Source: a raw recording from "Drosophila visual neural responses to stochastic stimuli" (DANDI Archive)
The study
The authors image neurons of the motion-detection circuit in the optic lobe of living Drosophila during visual stimulation, and alter ion channel expression in single cell types to ask how the timing of excitatory and inhibitory inputs relates to the speed tuning of motion detection.

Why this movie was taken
It is one of many recordings, here from a female control fly with no manipulation listed; others in the set have RNAi against the calcium channel cacophony in CT1. The inhibitory amacrine cell CT1 expresses GCaMP6f (brighter when calcium rises). One two-photon fluorescence panel, excitation 930 nm; part of the optic lobe imaged not stated. 195 frames, about 0.31 s apart, 0 to 59.69 s, each averaging 4 raw frames (10499-11278 of 11577), so fast changes are blurred. Times assume 13 Hz; the series header says 3 Hz, taken as an error. Scale and stimulus times are not recorded. Frames appear already motion-corrected: black margins and jumps are artefacts (304 raw frames were moved back). Stripes or uniform flicker are probably stray stimulus light. Smoothed by 1 px, fixed contrast; bleaching not corrected. The clip was not chosen for its content and may be uneventful.

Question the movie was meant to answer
Does the calcium signal of CT1 in a control fly change over time during a visual-stimulus session, and if so, where and how?

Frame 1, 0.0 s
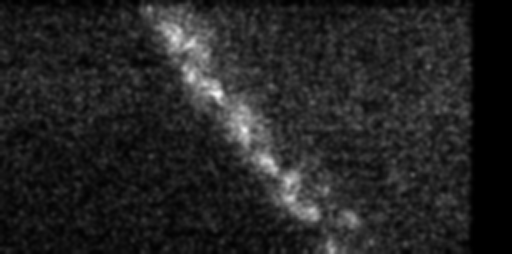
CT1 is a single, wide-field GABAergic amacrine cell in each optic lobe, which sends one terminal into every visual column of medulla layer M10 and lobula layer Lo1. Other work shows that its thin connecting neurites largely isolate these terminals electrically, so each behaves as a local unit: M10 terminals respond to brightening and Lo1 terminals to darkening. There they contact the dendrites of the direction-selective T4 and T5 cells, respectively, and supply inhibition on the null-direction side. The timing of that inhibition relative to excitation should help set which speeds these cells prefer. Cacophony, a voltage-gated calcium channel, probably shapes CT1 calcium and transmitter release; this control fly shows the undisturbed response for comparison.

Here CT1 terminals form one narrow, oblique layer crossing the neuropil, brighter than the dim tissue on either side. Clumps along it, separated by weaker gaps, probably correspond to terminals of neighbouring columns, though some may contain several. The single band fits either M10 or Lo1, and nothing here decides between them. GCaMP6f is visible along the whole layer with patchy brightness, but one frame cannot separate higher calcium from more indicator or membrane in focus. This is therefore a starting level, not evidence of a response.

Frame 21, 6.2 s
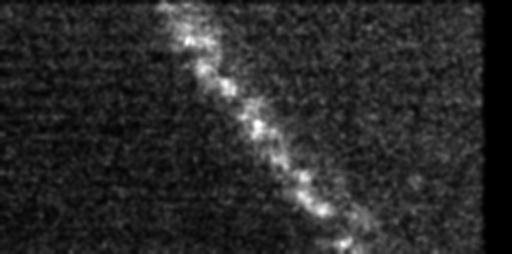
CT1 shows no clear calcium response over these six seconds. Its terminals keep the same order along the layer, with the same stronger clumps and weaker gaps. No terminal brightens and stays bright, and no rise spreads through the layer. The clumps look more compact at 6.2 s than at the start, but they alternate between compact and smeared in between. Shifts of the whole layer, blurred by frame averaging, explain this better than calcium entering individual terminals.

The persistence of the pattern suggests that much of the patchiness noted at the start is anatomy: terminals packed with indicator-bearing membrane, separated by thin neurites. Steady differences in resting calcium could add to it. The terminals are not necessarily silent. CT1 probably signals with graded voltage changes, so small or rapid calcium fluctuations in single columns could be lost in the noise and averaging, and without stimulus times this stretch may simply contain no strong drive.

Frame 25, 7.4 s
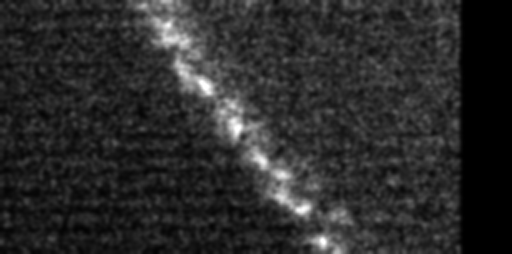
CT1 still shows no distinct calcium response in this stretch of 1.2 seconds. The whole row of terminals is displaced together while the margin widens, which reflects an image shift rather than any change in the cell. Following the terminals through that shift, the same strong clumps and weak gaps return in the same order. Several clumps in the middle of the layer look softer around 6.8 to 7.1 s and compact again by 7.4 s. Because neighbours soften and recover together, motion within the averaged frames is a likelier cause than calcium falling and rising.

If CT1 terminals act as separate units, as other work indicates, a local response should make one clump gain on its neighbours and hold that gain for a few frames, given GCaMP6f's decay of a few hundred milliseconds. None does so here. Weak or brief local signals remain possible, as does a shared change small enough to be hidden by the blur.

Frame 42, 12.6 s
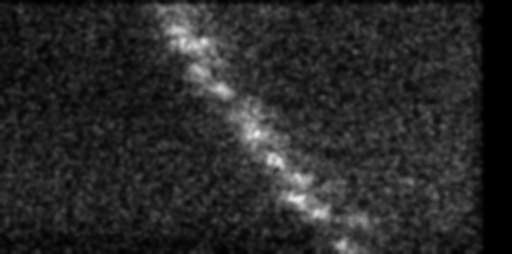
CT1 still gives no calcium response that stands out over these five seconds, although its surroundings suggest that the stimulus changes. The terminals keep their order along the layer, and none gains on its neighbours and holds that gain. The strong terminal in the middle of the row stays prominent through 11.7 s. The one just above it fades at 10.8 s, recovers by 11.7 s and fades again at 12.6 s, so its change is no larger than the flicker between frames.

The fine stripes across the tissue stop after about 9.2 s. In their place, the tissue around CT1 brightens and dims from frame to frame, more than twofold between its dimmest and brightest moments. This is probably a flickering visual scene. Once that light is subtracted, the layer stays within about 5% of its mean, apart from a slight excess at the very start. Fast responses of opposite sign could cancel within each averaged frame, and drive outside these columns' view would also be missed.

At 12.6 s most terminals look softer and dimmer together. A small shared drop in calcium could do this, but so could a slight movement in depth, and a single dim moment cannot separate them.

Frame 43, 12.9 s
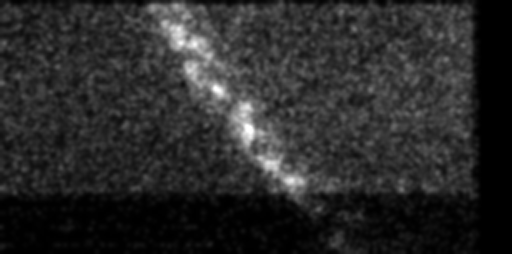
CT1 shows no calcium change that can be separated from stray light and movement in this 0.3 s step. The terminals nearest the lower edge of the layer appear to go dark, but the surrounding tissue darkens with them along a straight boundary. That is blank margin averaged into the frame, not calcium leaving those terminals, so their activity cannot be judged here.

Above that boundary the terminals keep their order. The strong terminal in the middle of the row and several of its neighbours look brighter and more compact than at 12.6 s. Most of that gain is shared by the tissue on both sides of the layer, which brightens by about half, so it is probably stimulus light rather than GCaMP6f. After subtracting it, the layer is only about 8% above 12.6 s and merely back to its usual level. The return of sharp terminals makes blur or a small depth shift the likelier cause of the softening noted at 12.6 s, although a small shared calcium rise remains possible.

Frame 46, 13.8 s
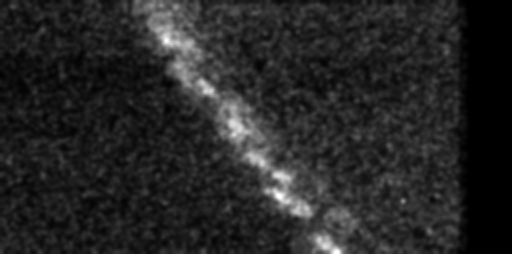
CT1 shows a changing balance of brightness among its terminals over this 0.9 s, but not a secure calcium response. The strong middle terminal stays bright and compact through 13.5 s, then softens at 13.8 s. The next two along the layer brighten at 13.2 s and have weakened by 13.8 s. Just beyond them, a neighbouring pair does the opposite, faint at 13.2 s and stronger at 13.5 and 13.8 s.

Opposite changes in neighbours are what independently signalling column terminals could produce, with calcium rising in some while it decays in others. However, the layer shifts during the last step and the blank margin recedes past this end, so a slight tilt or depth change bringing different membrane into focus is at least as likely. If the pair holds its gain once the layer settles, calcium becomes more plausible. Its reappearance supports the earlier reading that the margin, not calcium loss, had hidden it. The surrounding tissue also darkens, probably from less stray stimulus light, so some general dimming need not come from CT1.

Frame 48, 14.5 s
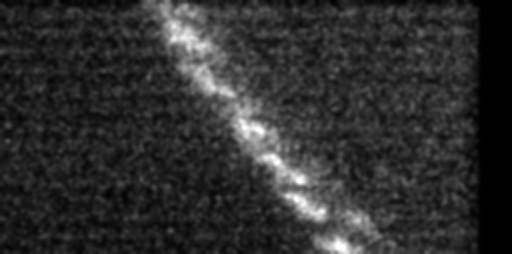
CT1's terminals brighten together at 14.2 s, the first change in this clip large enough to be a good candidate for a shared calcium rise. The strong middle terminal, the two beyond it and those further up the layer all gain, and a thin strand beside the lower clumps lights up with them. The surrounding tissue brightens too, so part of the jump is stimulus light. After subtracting it, the layer is still about 25% above its level at 13.8 s.

By 14.5 s the outlines soften and the middle terminal turns from a compact spot into a short hook, yet the signal summed across the layer has hardly fallen, even though the surrounding tissue has dimmed. Blur within the plane can spread light but should not add it, so blur and stray light are not enough. A shift in depth that brings more CT1 membrane into focus, as the strand might suggest, remains the main alternative.

The rise comes at the end of several seconds of flicker, and the fine stripes return at 14.5 s, so a change in the visual scene may have driven many columns in parallel. Earlier flashes as bright brought no such gain, so movement or arousal of the fly is also possible. The neighbouring pair noted at 13.8 s no longer stands out, which weakens the case for a local signal there.

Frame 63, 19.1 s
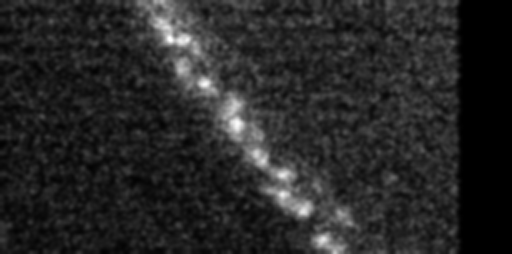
CT1's shared brightening fades early in this stretch: the signal summed over its layer is about half as far above baseline at 14.8 s and slightly below it at 15.1 s, then recovers. A calcium signal reported by GCaMP6f could fall this fast, and the dip might be an undershoot, but a return from a different focal depth would look similar. No sustained rise follows.

Afterwards the middle of the row varies unevenly. The strong middle terminal is smeared at 15.4 s, compact and brightest at 16.6 s, weaker and more diffuse by 17.5 and 18.5 s, and compact again at 19.1 s. The terminal above it, a streak at first, stays a distinct spot from 16.6 s onward, and the one below stands out at 17.5 and 18.5 s while the middle one is soft.

Because these neighbours do not all fade together, whole-layer blur alone is a weaker explanation here. Local calcium falling in one column is possible, yet the middle terminal also changes outline as the layer shifts, so a slight tilt or depth change remains likelier. The fine stripes persist through this period with little overall flicker, so stray light cannot explain the shared fall.

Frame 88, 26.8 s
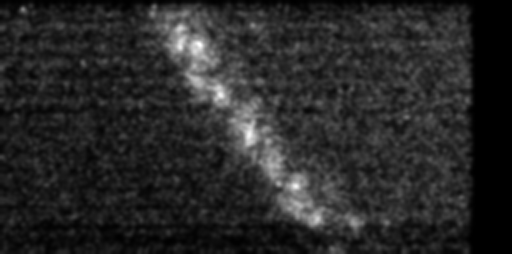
CT1 shows no sustained calcium rise over these 7.7 s, although the most prominent terminal below the middle of the row changes. The strong middle terminal remains identifiable throughout, compact at 24.3 s and drawn out at 25.5 s. Below it, one terminal stands out at 24.3 s, the next group along at 25.5 s, and the first regains prominence by 26.8 s as the other softens.

A moving pattern should drive neighbouring columns in sequence, so this could reflect local calcium signals. However, the order reverses, no gain lasts, and the whole layer moves repeatedly. At 21.5 and 25.5 s the gaps between terminals partly fill in, probably because movement smears neighbours together rather than because calcium spreads through the connecting neurites; distinct clumps return afterwards.

The fine stripes weaken after 19.1 s and return by 25.5 s, perhaps marking another change in stimulus light, again without a lasting change shared by the terminals. The softer row at 26.8 s does not by itself show lower calcium.

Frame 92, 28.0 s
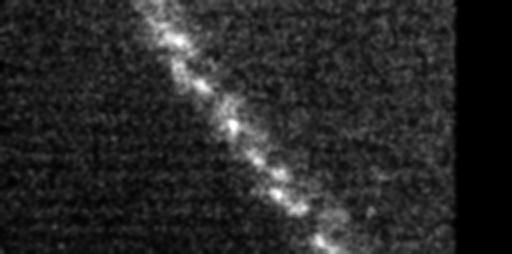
CT1 makes no calcium response here that can be told apart from movement. By 27.1 s the strong middle terminal and the one above it turn from soft patches into compact, brighter spots. They soften again at 27.7 s and are compact once more at 28.0 s. As they sharpen, the gaps beside them darken and the row narrows, so the signal is probably being regathered into the same terminals rather than added to them. A calcium rise would brighten the terminals without needing to clear the spaces between them. The quick recovery supports reading the soft row at 26.8 s as blur or a small depth shift. A small shared calcium rise could still be hidden within this sharpening.

A bright terminal appears at the lower end at 28.0 s only as the margin leaves that region, so its brightness cannot be called an increase. The compact middle terminal keeps a fainter patch beside it throughout, probably finer CT1 branches or a neighbouring terminal partly out of focus.

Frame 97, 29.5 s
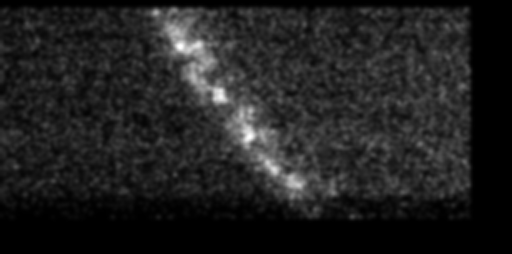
CT1 makes no sustained calcium rise over these 1.5 s, though prominence changes among the terminals below the strong middle one. The second terminal below it is brightest at 28.3 s, while the first stands out at 28.9 s as the second turns dimmer and irregular. Column terminals acting independently could alternate like this, but each gain lasts about one frame and outlines change with it, so a small shift or tilt in focus is likelier.

At 29.2 s most terminals draw out along the layer together, and several are partly compact again by 29.5 s, which fits movement better than calcium falling and recovering. The lowest pair is lost into the margin at 29.5 s, so its activity cannot be judged.

The fine stripes drop out for single frames here, at 28.6 and 29.2 s, as the terminals smear, so averaging shifted frames probably erases both. Such brief gaps are not changes in the visual scene. The earlier absences, at about 9.5 to 14.2 s and 19.7 to 24.3 s, are different: each lasted close to five seconds and came with more frame-to-frame flicker, so they probably do mark alternating stimulus periods.

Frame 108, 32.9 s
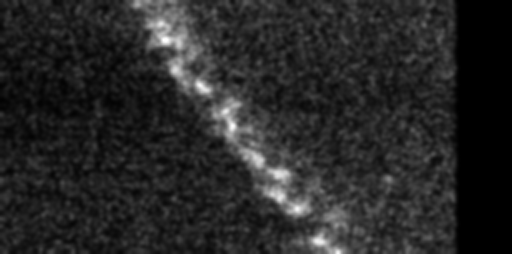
CT1 makes no sustained calcium rise over these 3.4 s. At 30.2 s nearly all its terminals soften into a continuous streak, then separate into spots by 30.8 s. The signal summed across the upper part of the layer hardly changes meanwhile, so the light is spread out rather than lost. Movement is therefore the likelier cause, not calcium falling in every column.

The lower terminals are lost into the margin at 31.4 s, but at 30.8 s and from 31.7 s onward the same four clumps appear below the strong middle terminal, with another after a wider gap. This recurring arrangement is probably anatomy: neighbouring column terminals, or branches of them, joined by thin neurites. The first and third clumps sharpen at 32.3 s, but both soften by 32.9 s as the middle terminal lengthens and the layer shifts, so no local calcium signal is established.

The surrounding tissue flickers again, brightest at 29.8, 30.8 and 31.4 s and dim from about 32.0 to 32.9 s. Because that change extends beyond CT1's terminals, it is probably stimulus light. The layer, once that light is subtracted, does not follow it.

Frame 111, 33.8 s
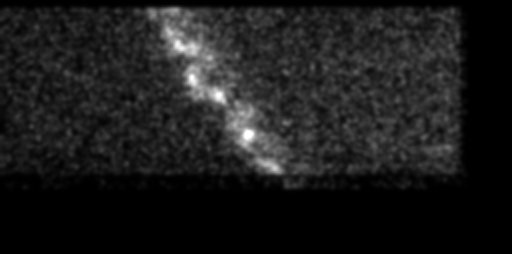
CT1's strong middle terminal changes most over this 0.9 s, but a local calcium rise is not established. Drawn out at 32.9 s, it is compact and bright at 33.2 s, weaker at 33.5 s, and a round, brighter spot at 33.8 s. The first terminal below it stays soft and elongated at 33.8 s, so this is not uniform sharpening of the row. Electrically separate column terminals could differ in this way, with calcium entering one and not its neighbour. However, the middle terminal also changes outline, and the layer makes a large shift at 33.8 s, so a tilt or depth change that brings its densest membrane into focus remains at least as likely. If the gain holds once the layer settles, calcium would become more plausible.

The second terminal below sharpens at 33.5 s, then it and those beyond are lost into the margin, so whether that gain lasts cannot be judged. The terminals above keep their order without a sustained rise.

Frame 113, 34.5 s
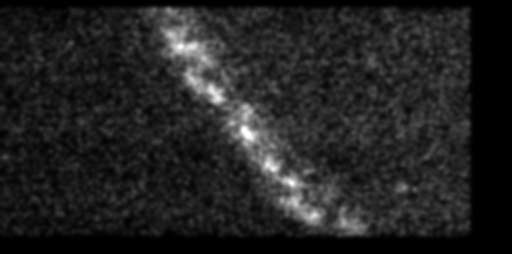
CT1's strong middle terminal gives no evidence of a local calcium rise here. It is still bright at 34.2 s, and by 34.5 s it is drawn out along the layer with a lower peak. Summed over the terminal, however, its signal is almost the same at 33.2, 33.8 and 34.5 s. The round spot at 33.8 s was therefore mostly light gathered into a tighter outline, and its softening is light spread out again, rather than calcium entering and leaving. Movement or a small depth shift would do this.

The second terminal below it is compact and bright at 34.2 s, as it was at 33.5 s before the margin hid it, then clearly weaker at 34.5 s. A short calcium rise in that column is possible, but the missing view between and the sharpening of its neighbours leave this unproven.

The lower clumps are back by 34.5 s, including the one beyond the wider gap. Their return in the same order supports stable column anatomy; it is not a sign of calcium rising.

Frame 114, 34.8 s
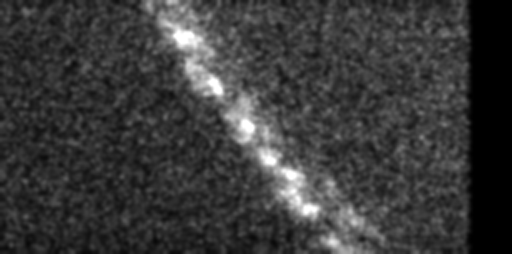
CT1's terminals brighten together in this 0.3 s step, from the upper end of the layer to the clumps below the strong middle terminal, a second good candidate for a shared calcium rise. Tissue on both sides of CT1 brightens too, by about two thirds and to the highest level so far, so the visual scene probably turns uniformly bright. That stray light is not the whole explanation: after subtracting it, the layer is still about 19% above 34.5 s.

The gain is found in the fainter membrane between and beside the terminals as well as in the spots. The row as a whole is no sharper than before, so signal is not simply being regathered. The thin strand beside the lower clumps also stands out, as it did in the shared brightening at 14.2 s. Either its calcium rises with the terminals, or a similar depth shift recurs.

A light increment across many columns could raise calcium in this way, with each terminal responding separately to its own input. In other work M10 terminals respond to brightening (PMC7069908), whereas Lo1 terminals lower their calcium where the brightening falls on their receptive-field centre (PMC8371135). The timing would thus suit M10, but one coincidence does not identify the layer, and earlier single flashes brought no clear gain.

The layer extends further at its lower end only because the margin has receded.

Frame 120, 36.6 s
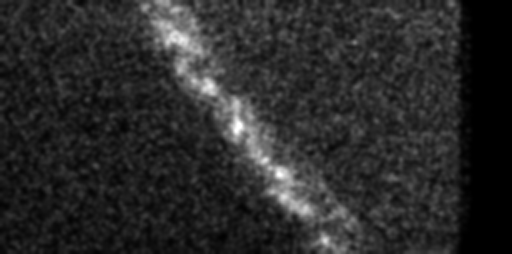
CT1's shared brightening at 34.8 s fades within about 0.6 s although the bright light stays on. Its terminals soften into a more continuous band at 35.1 s and are dim and diffuse at 35.4 s. Summed across the layer, the signal falls from about a quarter above baseline to about 9% below it, while the surrounding tissue hardly dims. Smearing within the plane contributes to the lost outlines but cannot remove that much light, and stray light cannot explain the fall.

A brief calcium rise that decays during steady light would fit the band-pass responses reported for CT1 (PMC7069908), with the low point perhaps an undershoot. A shift in depth could still produce the same loss.

At 36.0 s the terminals are again compact, in the same order, and the layer has recovered to about 9% above baseline, well short of 34.8 s under nearly the same light. The spots soften again at 36.3 s, and by 36.6 s the middle terminal is drawn out while the surrounding tissue starts to darken. No sustained or local calcium response is established; the transient shared one remains the best reading of the previous step.

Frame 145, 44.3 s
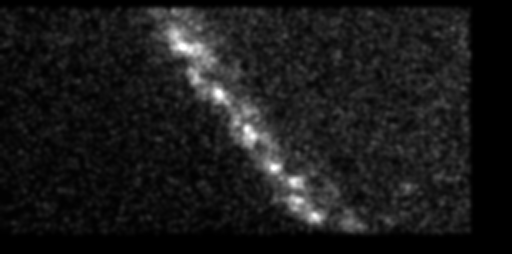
CT1 settles to a steady level as the visual stimulus apparently ends. The tissue around it drops to less than half its recent brightness between 36.6 and 36.9 s and then stays constant, with no flicker and no stripes, so the screen is probably dark or blank. The layer is slightly raised at 36.9 s, about 14% above its later level, returns within about a second, and then varies by only a few per cent to 44.3 s. Losing the stimulus therefore leaves CT1's fluorescence close to where it was. The small bump could be a response to dimming, but the terminals are also unusually sharp at that moment.

The terminals alternate between diffuse (37.8 and 40.6 s) and compact (39.1, 43.1 and 44.3 s), always in the same order. Because the summed signal barely changes, recurring blur or focus shifts explain this better than shared calcium entry. The terminals remain strong in the dark surround, so most of their signal is GCaMP6f in CT1, although resting calcium and indicator density still cannot be separated.

The first terminal below the middle one is diffuse at 43.1 s while its neighbours are compact, then becomes a bright spot at 44.3 s. Calcium entering that column alone is possible, but its changed outline and similar compactness at 39.1 s favour a local focus change.

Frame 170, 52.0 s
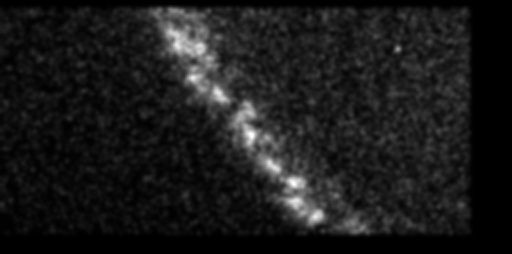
CT1 brightens along its whole layer between about 47.7 and 50.8 s, the largest shared change so far. The layer climbs to some 20% above its preceding level by 48.6 s, eases back, then jumps at 50.2 s to about 35% above it. It stays there at 50.5 s, has more than halved its gain by 50.8 s and is back to baseline by 51.1 s. Terminals at every level gain by a similar proportion at the peak and keep their pattern. A calcium rise shared by many columns would do this, and the rapid fall suits GCaMP6f.

Stray light cannot be the cause, because the surrounding tissue stays dark and steady. Nor can blur within the plane, which would not add signal. With no sign of a stimulus, the drive may be internal, such as arousal or movement of the fly, although nothing here reports either. The thin strand beside the lower clumps brightens even more than the terminals at 50.2 s, is still clear at 50.8 s, and fades by 51.1 s. That could be calcium in a fine branch, but also a depth shift bringing the branch and more terminal membrane into focus, the main remaining doubt.

Against this shared change, local differences are small. The terminal above the middle one leads at 48.0 s, and both are moderate again by 52.0 s, so no lasting local rise is established.

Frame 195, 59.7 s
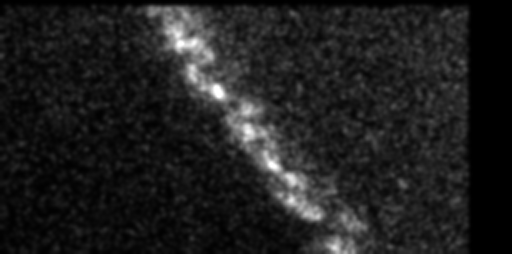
CT1 ends the clip with another shared brightening. From about 57.8 s the signal across its whole layer climbs to some 25% above its quiet level of 38 to 47 s by 59.4 s, and is still about 19% above it at 59.7 s. It lasts about two seconds, into the last frame, so its decay is not seen. The surrounding tissue stays dark, so stimulus light is not the cause. The rise is present at 58.8 and 59.4 s when the terminals are soft as well as at 59.1 and 59.7 s when several are compact, so sharpening alone does not create it. The strand beside the lower clumps brightens less than the terminals, unlike at 50.2 s. A shared calcium rise therefore fits, but a slow drift in depth could also bring more CT1 membrane into focus.

On top of this, the balance among terminals keeps shifting: the first terminal below the middle one is diffuse at 53.2 s, distinct at 57.2 s, softer at 58.5 s and a bright spot at 59.7 s. The terminal above the middle one is also compact at 59.7 s, while the middle one and the lower clumps are softer. Separate calcium signals in single columns could do this, but both bright terminals have sharpened this way before, and a tilt in focus remains likelier.

Across the minute, CT1's terminals keep their order while the layer as a whole brightens and recovers, with no secure response confined to one column.

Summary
CT1 is one wide-field GABAergic amacrine cell. Other work shows that it places a terminal in every column of M10 and Lo1 (PMC6338461), each acting almost alone (PMC7069908). There it supplies null-side inhibition to T4 or T5. Cacophony probably helps couple voltage to calcium in these terminals.

Here CT1 forms one oblique layer of GCaMP6f-bearing clumps, either M10 or Lo1, which keep their order from 0.0 to 59.7 s. Stray light suggests what the fly saw: until 34.5 s, frame-to-frame flicker alternates about every five seconds with a steadier, finely striped background (stripes at 4.6–9.2, 14.5–19.1 and 24.6–29.5 s). The field is then uniformly bright from 34.8 s and dark from 36.9 s to the end. With that light subtracted, CT1's layer mostly stays within about 10% of its mean, but it brightens as a whole near 14.2–14.8, 34.8–35.1, 47.7–50.8 and 57.8–59.7 s. Neighbours also vary unequally, usually with altered outlines or shifts of the layer, so movement or focus is the likelier cause of those local changes.

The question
Yes: CT1's fluorescence changes over time, and the clear changes are shared along the layer rather than local. The layer rises by about 25% at 14.2–14.5 s, about 19% in one step at 34.8 s, about 35% above its quiet level at 50.2–50.5 s after a slower climb from 47.7 s, and about 25% by 59.4 s. The first three return to baseline or slightly below within roughly a second of their peaks; the last is cut off by the end. Stray light does not explain them, least of all the two in the dark, and blur within the plane should not add signal. Shared calcium rises are the likely reading, but a depth shift is not excluded, because a thin side strand brightens with the first three.

The link to the stimulus is weak. The rise at 34.8 s coincides with the bright field, and the one at 14.2 s with the end of a flicker period, yet comparable flashes brought no gain and the largest rise came in darkness. Arousal or movement may contribute. When the stimulus ends, the layer settles close to its earlier level. No column shows a secure response of its own; fast or local signals could be averaged away. One control clip says nothing about cacophony's role.

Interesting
1. The layer brightens without any sign of a stimulus (47.7–50.8 and 57.8–59.7 s). Another control fly in this set also shows layer-wide brightening lasting several seconds. If each terminal is electrically isolated, a common input or a modulator must reach many columns at once. I am fairly sure of the fluorescence change and moderately sure that calcium is involved. Imaging with a calcium-insensitive red label in CT1 while filming the fly's movements would test both.

2. The rise at 34.8 s fades in about 0.6 s although the light stays on. This would suit a band-pass response to brightening, as expected of M10 terminals, but it is a single event. Repeated full-field steps with depth-tracked imaging would show whether it recurs and identify the layer.

3. CT1's clumps differ in size and brightness, with a recurring wide gap near the lower end. Columns may hold different amounts of CT1 membrane, or the plane may cut them unequally. The order is secure, but assigning one clump to one column is a guess. A column marker such as labelled Mi1 (medulla) or Tm1 (lobula) would help.

